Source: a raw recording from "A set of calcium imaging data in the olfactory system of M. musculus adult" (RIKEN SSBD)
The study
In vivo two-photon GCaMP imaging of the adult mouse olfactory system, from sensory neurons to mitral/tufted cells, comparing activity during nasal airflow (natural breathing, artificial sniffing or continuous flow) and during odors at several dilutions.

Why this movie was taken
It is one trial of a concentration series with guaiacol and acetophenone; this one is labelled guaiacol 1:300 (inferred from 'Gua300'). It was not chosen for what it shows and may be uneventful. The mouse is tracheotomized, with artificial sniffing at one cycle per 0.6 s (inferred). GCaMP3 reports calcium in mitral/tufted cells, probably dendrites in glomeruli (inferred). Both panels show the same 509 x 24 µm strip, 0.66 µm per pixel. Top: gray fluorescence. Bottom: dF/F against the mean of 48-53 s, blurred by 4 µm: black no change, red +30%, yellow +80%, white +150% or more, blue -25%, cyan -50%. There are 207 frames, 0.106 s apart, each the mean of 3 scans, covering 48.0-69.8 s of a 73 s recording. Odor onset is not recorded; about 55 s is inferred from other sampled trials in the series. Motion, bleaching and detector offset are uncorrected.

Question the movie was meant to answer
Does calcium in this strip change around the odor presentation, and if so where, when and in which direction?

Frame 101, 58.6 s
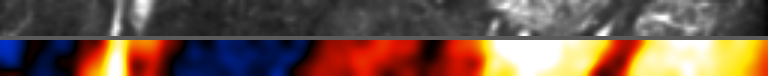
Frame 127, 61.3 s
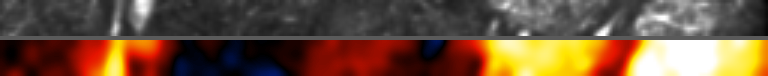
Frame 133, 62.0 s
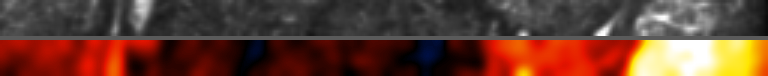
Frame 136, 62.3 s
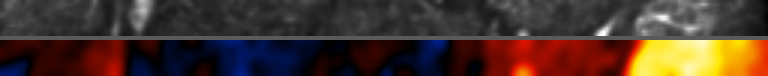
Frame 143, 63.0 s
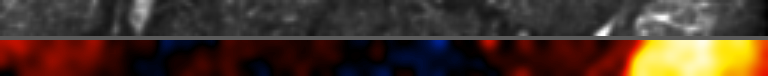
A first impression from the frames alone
Release from suppression coincides with the end of drive in the first glomerulus, while the second glomerulus is still strongly excited. Frames: at about 61.0-61.3 s the first glomerulus misses most of its sniff-driven recharge. On the same sniff, the far end turns from slightly below to above baseline and the tissue beyond the blunt process returns to baseline. The slim process and third stretch are already falling. The second glomerulus stays above about 100% for roughly two more seconds, yet the unexcited tissue swings again. Inference: excitation of the second glomerulus is not enough to keep the suppression going. Suppression may need the first glomerulus or other unseen glomeruli with its time course. Otherwise it may arise in the nose and lift when guaiacol falls below a level that the second glomerulus's receptor still detects. This separation is sharper than the general statement that the rhythm returned when the odor ended.

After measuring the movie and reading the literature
Sniff rhythm returns while one glomerulus stays excited
In both of the two trials where one strongly excited glomerulus kept responding after guaiacol ended, nearby silenced tissue in one mouse's olfactory bulb still regained its sniff rhythm within about two sniffs, so that glomerulus's activity alone was not enough to keep it silent.

What could not be tested comes first. No movie shows the first glomerulus ending at a time different from the odor (0 of 5), and there is no odor trace, sensory-terminal image or manipulation. The cause of suppression is therefore open.

What is seen is solid. During guaiacol, two stretches of this bulb lose most of their sniff-linked calcium rhythm. In the 1:300 trial the left end regains its full 0.13 dF/F swing in the sniff starting at 61.06 s, when the first glomerulus's recharge collapses from 0.58 to 0.20. Tissue beyond the blunt process follows one sniff later, not together as first described. The second glomerulus is then above +200%, still recharging with each sniff, and halves only at 64.4 s. Nine of nine sub-regions agree in both trials where it outlasts the odor.

Across dilutions, release came ten sniffs after the first response at the left end and eleven beyond the blunt process, in four of four guaiacol trials, to a resolution of one sniff. The second glomerulus meanwhile ended anywhere from 61.9 s to beyond 69.8 s. The strict test exists in one trial. In 1:100 its post-odor level lies inside its range during odor, yet swings are 57-153% of baseline instead of -13 to 47%. In 1:300 its post-odor level is below its odor range. So its activity is not sufficient for full suppression, in 2 of 2 trials where this could be seen.

Several measurements resist a stronger claim. Swings are lower in both trials with the lingering response than in both guaiacol trials without. In 1:300 the swing beyond the blunt process grows as the second glomerulus decays (Spearman -0.87), though a similar drift of mean signal occurs without it in 1:2700. A weak influence stays possible. The first glomerulus is not established as the source: in acetophenone the left end stays silent with it at 0.92, below the 1.2-1.5 at which the left end recovers in guaiacol, though decaying calcium lags input.

Could processing have made this? Averaging three scans and smoothing cannot make neighbouring regions end seconds apart, and motion is negligible. The narrow strip does hide other glomeruli, which may be the true sources, and the excerpt ends before the 1:100 response does.

The nearest paper opened, PMC6367436, already shows that few surrounding sites inhibit a given output cell; PMC8578712 and PMC8059884 point to different origins for suppression. What remains new is this natural dissociation at odor offset, in one mouse. The likely source paper was not readable. Imaging sensory terminals in the silenced glomeruli across offset would separate nose from bulb.

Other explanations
R1. Odor inhibits these glomeruli's own sensory neurons in the nose. For: on and off within a sniff or two at all dilutions. Against: similar suppression over 81-fold dilution needs saturation. About 35%; untested.
R2. Network inhibition from many, mostly unseen, glomeruli with the odor's time course. For: glutamate blockers eliminate M/T suppression in PMC8578712. Against: PMC8059884 finds suppressed glutamate accompanying suppressed M/T calcium. About 40%; untested.
R3. Selective inhibition from G1, slim process or third stretch. For: per-cycle 'beyond' swing fits G1 better than G2 (guaiacol R2 0.87 against 0.66), but this mostly contrasts odor with no odor. Against: acetophenone left end. About 15%.
R4. G2 adds a weak suppression (can coexist; about 40%, raised after the recheck). For: 62-66 s swings are lower in both trials with lingering G2 than in both guaiacol trials without: left 74-99% against 98-128%, beyond 108-126% against 126-143%. In 1:300 'beyond' swing and mean rise as G2 decays (Spearman -0.87 and -0.93, n=13). Against: the left-end swing shows no relation to G2 (0.10, 0.31); in 1:100 'beyond' is -0.53, p=0.08; in 1:2700, without lingering G2, the 'beyond' mean drifts similarly (-0.61, p=0.03), so time itself may explain it.
R5. Slow indicator decay in G2: rejected; sniff-locked recharges persist, and the same G2 falls within about a second in 1:2700.
R6. Motion, scaling, averaging: under 5%.

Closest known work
Nearest opened: PMC6367436 (passages). Optogenetic spots in anesthetized mice; on average 5.3% of surrounding spots inhibit an M/T cell. Same: most active sites do not suppress a given cell. Different: spikes and light. Left as new: a natural odor-offset dissociation of one excited glomerulus from suppression, in 2 trials of one mouse.
PMC8578712 (passages): M/T suppression persists after GABA-B block and is eliminated by APV+NBQX; no offset dissociation in passages read.
PMC8059884 (passages): suppressed M/T calcium accompanied by suppressed glutamate; some responses return slowly after offset; the two not related to each other in passages read.
PMC11908152 (passages): excitation and suppression of M/T glomeruli scale with concentration; a partly opposing result.
PMC13116878 (passages): airflow contributes to basal glomerular activity.
PMC7335155 (passages): OSN antagonism and inhibitory responses.
PMC6597857 (passages): inhalation-linked suppression is rare.
PMC4219419: opened, searched words not matched.

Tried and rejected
Motion or repeated frames, slow indicator decay, and a fitting artefact (phase-free amplitude and third-stretch comparison): rejected. Simultaneous full recovery of the stretches: rejected (one sniff apart, 4 of 4 guaiacol).
Earlier wording withdrawn: release at '5.98-6.00 s' overstated precision, since cycles lie on a grid; it is 10 sniffs, resolved to one sniff. 'Essentially no suppression' from G2 is narrowed to 'not sufficient'.
Pooled G1/G2 regression is uninformative on cause. Acetophenone recovery thresholds gave inconsistent values (60.71 s beyond; 61.91 and 61.31 s left) because 'beyond' was only partly suppressed and one left value sat at the threshold; not used.
Other measurements against: in 1:100 the left 2-20 mean falls back to -0.10 to -0.11 at 66-70 s while G2 is still 1.5-1.75 (swing 69-78%), and in 1:300 its swing is 67% at 66-68 s when G2 is only 0.25; these late dips do not track G2 consistently.

